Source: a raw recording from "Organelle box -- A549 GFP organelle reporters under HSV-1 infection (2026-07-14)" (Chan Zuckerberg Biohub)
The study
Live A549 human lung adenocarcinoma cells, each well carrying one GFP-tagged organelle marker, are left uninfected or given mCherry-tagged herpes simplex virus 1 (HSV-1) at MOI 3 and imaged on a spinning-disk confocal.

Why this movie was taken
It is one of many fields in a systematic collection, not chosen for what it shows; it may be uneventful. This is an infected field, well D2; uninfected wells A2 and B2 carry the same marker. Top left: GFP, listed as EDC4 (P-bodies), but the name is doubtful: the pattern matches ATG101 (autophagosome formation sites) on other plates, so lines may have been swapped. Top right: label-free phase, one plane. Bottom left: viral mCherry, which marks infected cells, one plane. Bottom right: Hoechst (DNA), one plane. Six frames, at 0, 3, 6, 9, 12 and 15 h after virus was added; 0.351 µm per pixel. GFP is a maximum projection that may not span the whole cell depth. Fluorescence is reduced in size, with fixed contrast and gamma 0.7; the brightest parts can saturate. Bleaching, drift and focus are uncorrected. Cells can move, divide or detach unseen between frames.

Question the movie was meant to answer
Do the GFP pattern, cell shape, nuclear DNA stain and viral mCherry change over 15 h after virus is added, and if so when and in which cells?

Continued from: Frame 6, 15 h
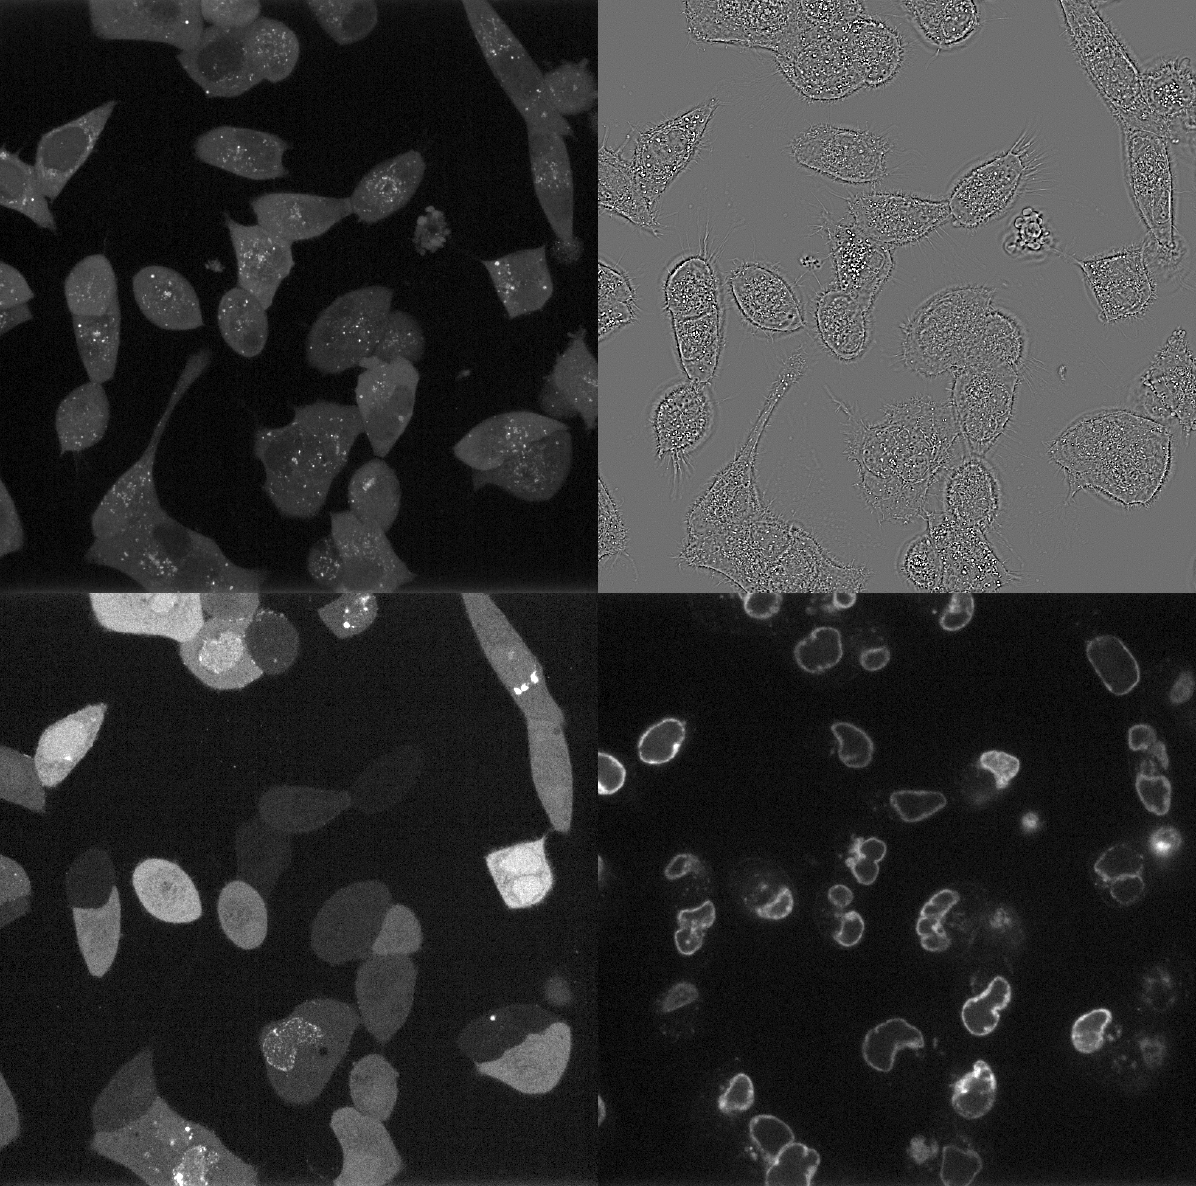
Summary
HSV-1 takes over the A549 nucleus, displacing host chromatin as viral proteins accumulate, but individual cells progress at different rates. At 0 h the cells are spread, with textured nuclei and no mCherry. By 3 h many have retracted or rounded, still without mCherry. At 6 h mCherry appears clearly in about eight cells and faintly in a few more, already as nuclear granules in two and as nuclear enrichment in the brightest spindle-shaped cell. By 9 h roughly twice as many cells are positive and about a third of measurable nuclei are hollow; by 12 h about two-thirds are, consistent with replication compartments filling nuclear interiors. By 15 h most cells are positive, nuclear-rim foci have grown in one cell, and granules trace more of the edge of the kidney-shaped nucleus, suggesting but not proving assembly. Two cells at the lower edge appear to fuse between 12 and 15 h. GFP puncta, probably not P-bodies given their juxtanuclear and ring-like forms, become dimmer but persist. Most cells remain attached, so infection has not caused widespread lysis.

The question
Mostly answered for virus, DNA and shape. Viral mCherry rises from 6 to 15 h, unevenly between cells. The DNA stain changes from hints at 3 h to hollow nuclei in a few cells at 6 h and the majority from 12 h, including some mCherry-negative cells; two uninfected fields from different wells show none. In other work, replication compartments and chromatin margination likewise grow together after about 4 h in Vero cells (PMC6832731). Cell cover falls from 67% to 29% of the field, beginning before mCherry, whereas uninfected cells spread and divide; the loss is therefore linked to adding virus, although an effect of the inoculum itself is not excluded without knowing whether controls were mock-treated. GFP remains unresolved: puncta keep their density per cell area, but their amplitude falls by about half, against roughly 10–20% in uninfected fields. A second field of the same well agrees, but one from another infected well falls little, and no clear response tracks viral load, so bleaching, focus, rounding and infection cannot be separated. The marker must be identified before the GFP can be read as P-body or autophagy biology.

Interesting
1. Two touching cells at the lower edge differ about sevenfold in cytoplasmic mCherry at 12 h and share nearly one level at 15 h, because the bright cell loses signal as the dim one gains it; the border also disappears in GFP and phase. Local fusion driven by viral glycoproteins is the best reading, with fairly high confidence in cytoplasmic mixing and less in its cause. Test with a membrane dye, faster imaging and mixed cells carrying two cytoplasmic colours.

2. The elongated cell near the top stays hollow and mCherry-negative from 9 to 15 h, and a central cell's nucleus is partly hollow at 12 h before it becomes mCherry-positive, yet that cell's neighbour becomes faintly positive with dense chromatin. Replication may precede visible reporter, or infection may stall; moderate confidence in the first, low in the second. Test by staining ICP4, ICP8 and viral DNA in the same cells.

3. mCherry takes different nuclear forms: coarse granules in the kidney-shaped nucleus, smoother filling in the bright spindle-shaped cell and the bright cell on the right, and large foci on the nuclear rim of the elongated upper-right cell. These could be capsid assembly sites versus soluble protein, or different stages. The difference is clear, its meaning uncertain. Test by identifying the tagged protein, then using correlative electron microscopy.

